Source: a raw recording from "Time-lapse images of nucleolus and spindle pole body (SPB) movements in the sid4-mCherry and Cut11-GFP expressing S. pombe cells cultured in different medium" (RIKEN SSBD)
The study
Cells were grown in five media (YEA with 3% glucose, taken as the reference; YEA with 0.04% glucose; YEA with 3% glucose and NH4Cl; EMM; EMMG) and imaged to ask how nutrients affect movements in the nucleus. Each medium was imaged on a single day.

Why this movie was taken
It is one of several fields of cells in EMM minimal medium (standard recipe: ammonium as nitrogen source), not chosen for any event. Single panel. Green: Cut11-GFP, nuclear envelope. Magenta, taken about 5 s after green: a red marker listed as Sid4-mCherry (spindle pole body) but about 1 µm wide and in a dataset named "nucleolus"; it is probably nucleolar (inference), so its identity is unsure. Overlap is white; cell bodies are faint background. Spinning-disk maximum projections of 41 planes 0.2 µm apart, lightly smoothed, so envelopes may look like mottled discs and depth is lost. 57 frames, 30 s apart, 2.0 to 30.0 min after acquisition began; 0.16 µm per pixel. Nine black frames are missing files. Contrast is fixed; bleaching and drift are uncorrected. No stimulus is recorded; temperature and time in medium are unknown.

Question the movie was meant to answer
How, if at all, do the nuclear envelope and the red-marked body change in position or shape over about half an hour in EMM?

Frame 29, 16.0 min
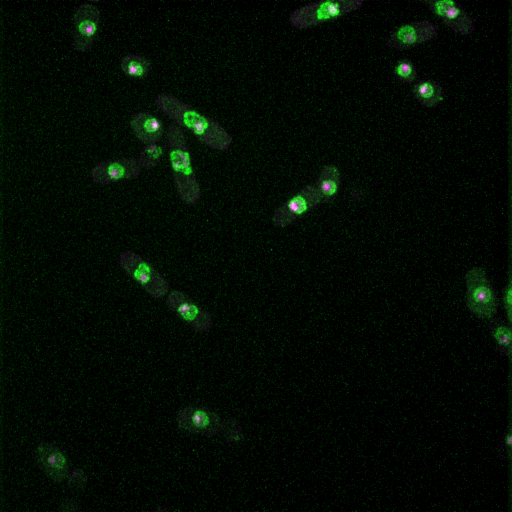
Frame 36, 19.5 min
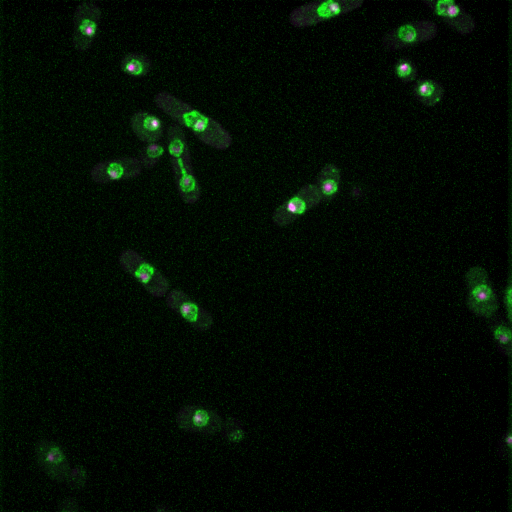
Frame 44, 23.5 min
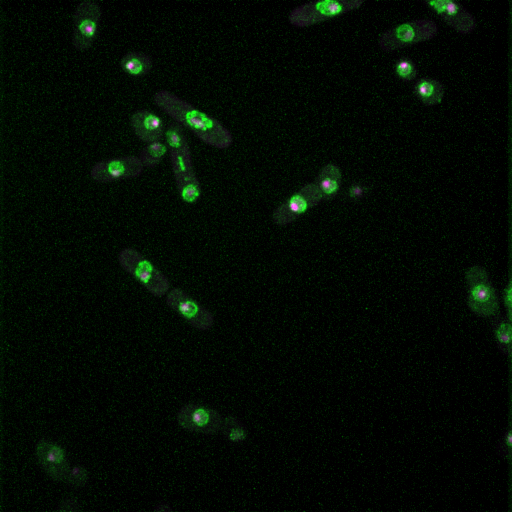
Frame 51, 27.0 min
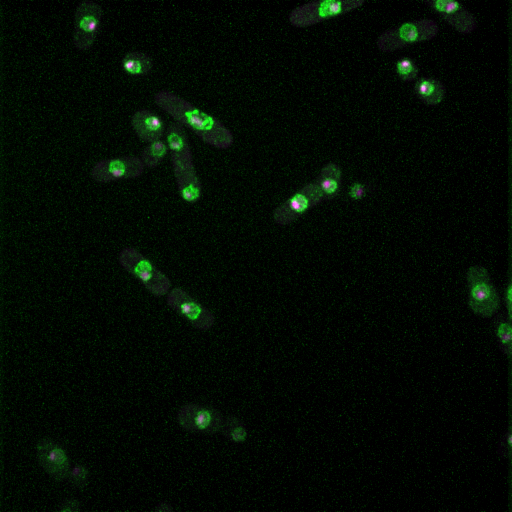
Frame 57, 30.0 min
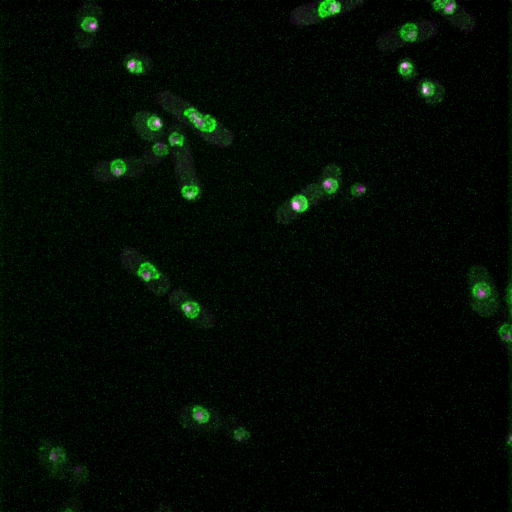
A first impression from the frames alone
Daughter nuclei recoil inward as the mid-bridge Cut11 bar breaks up. Seen: separation peaks near 9.5 µm at 25.0 min, the bar fragments by 26.0 min, and the nuclei come back about a tenth and settle near 8.5 µm. Established: in other work, midzone pore removal opens the envelope and leads to spindle disassembly. Inference: losing the spindle strut releases a stored load, from bridge membrane tension, compressed cytoplasm at the cell ends or microtubules pushing from the tips. A recoil that stops short of full collapse could report how much load the late spindle bears. One cell only.

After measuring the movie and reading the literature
Daughter nuclei move back after their bridge dissolves
In seven of eight fission yeast divisions that could be measured, the two daughter nuclei, seen in flattened images, ended up 0.6 to 1 micrometre closer together after the thin bridge between them dissolved, but what moves them was not tested.

At the end of fission yeast mitosis the daughter nuclei are held apart by a long spindle inside a narrow envelope bridge. The bridge opens locally and the spindle is dismantled (established; restated in PMC9018073). Do the nuclei then spring back?

The cause could not be tested: the movies are flattened projections without tubulin, so neither depth nor force nor spindle breakdown was measured. The one timing test available gave a mixed answer.

What is seen is simple. In the main cell separation rises to 9.27 um at 24.5 min, falls to 8.22 um at 27.0 min as the Cut11 bar vanishes, and rebounds to about 8.6 um. The upper nucleus does most of the moving, and it also dims and recovers, so depth changes may contribute. Quiet nuclear pairs mostly vary by less than 0.4 um, but one reached 0.82 um. This cell alone would be weak evidence.

Seven further divisions, four in rich medium with NH4Cl and three in rich medium, were measured. Including the main cell, 8 of 8 end closer and 7 of 8 by 0.6-1.05 um; the eighth changes by only 0.14 um at first. Only three of these falls exceed the noisiest control, which used a different statistic. Kymographs show outer borders moving inward in the readable cells. Two other EMM movies offered no event in the sampled frames, so a repeat in EMM, or any nutrient effect, is untested.

Timing divides the cases. The fall clearly coincides with bar loss in three of eight; two start earlier, two lag by minutes, and one first moves apart. In one of four cells traced, the bridge bows into an S while the nuclei stand still, adding about 0.8 um of length, as expected of a strut lengthening between blocked ends. Yet after that bridge is severed the nuclei hardly move for some minutes. This counts against a simple released spring. Slack, curling stalks argue against membrane tension, one of the first reader's suggested loads.

Release of a compressed spindle therefore remains the leading idea, at about 0.45, with ordinary microtubule-based return of the nuclei close behind at 0.35; both may act in sequence, a quick step then slow centring, as one NH4Cl division suggests. Spindle compression and buckling are already studied (PMC12871194), and the key bridge-opening paper could not be opened. What is left as new is modest: a count and size for the inward movement after natural bridge loss. 3D tracking with tubulin would decide the cause.

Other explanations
Microtubule-based return of nuclei toward daughter-cell centres (ordinary positioning): about 0.35. For: gradual or delayed approach in several cells, slow continued approach in N4_4 (8.65 to about 7.9 um over about 6 min). Against: fast step at bar loss in 3 of 8; partial outward rebound in the main cell, which simple strut relaxation does not predict either. Untested without tubulin.
Minus-end motors collapsing the half-spindles: about 0.1; lead only from a title (PMC8790213), untested.
Bridge membrane tension: about 0.05. Against: severed stalks curl slackly in Y_A and approach continues after severing.
Projection, tilt or focus: about 0.05 for the whole set, clearly higher for the main cell. A maximum projection could create or exaggerate a fall if a cell tilts; same sign in 8 of 8 makes it unlikely as a general cause but does not exclude it in single cells.
Tracker drawn to the bridge: unlikely; kymographs and usable outer edges also move inward, though outer edges failed in the main cell and Y_C and were noisy in Y_A.

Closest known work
Nearest opened: PMC9018073 (passages), S. pombe anaphase B with Cut11-mCherry. Same bridge and marker; it states that the bridge envelope disassembles locally and triggers spindle disassembly. Its spindle-length traces stop at disassembly; the passages read do not report nuclear separation afterwards. Left as new: the count and size of the inward movement after natural bridge loss, in eight divisions.
PMC12871194 (opened by passages): nuclear-envelope compression and buckling of the spindle, and laser ablation. Same idea of a loaded spindle; differs in using cerulenin, an optical trap and ablation.
PMC1993828 (opened by passages): envelope mechanics; end-of-anaphase recoil not found in the passages read.
PMC7610560 (Dey 2020; attempted, not in the open collection): local bridge disassembly; may show the movement, unchecked.
PMC8790213 (not opened; title in a reference list): motors collapse the spindle after laser ablation.
Return of daughter nuclei after spindle breakdown is recalled from classical work; a lead, not checked.

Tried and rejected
Laplacian tracker stuck on ring edges; discarded. Small-radius centroid tracker lost several nuclei and jumped, notably Y_C; lead only. Outer-edge detection failed for the main upper nucleus (neighbouring cell) and Y_C, and had outliers in N4_3, N1_1 and Y_A. Disc tracker wandered in the main cell at frames 42-45, so a check is used there; the eight values thus come from two trackers. NH4Cl field 1 (N1_1) excluded for focus drift. N4_2 shifts bodily at frames 24-25. Controls were measured with the centroid tracker in the main movie only, as 5-step falls rather than the before/after medians used for repeats, so no formal significance is claimed; 3 of 8 median falls exceed the largest control fall (0.82 um) and 7 of 8 exceed the next (0.39 um).

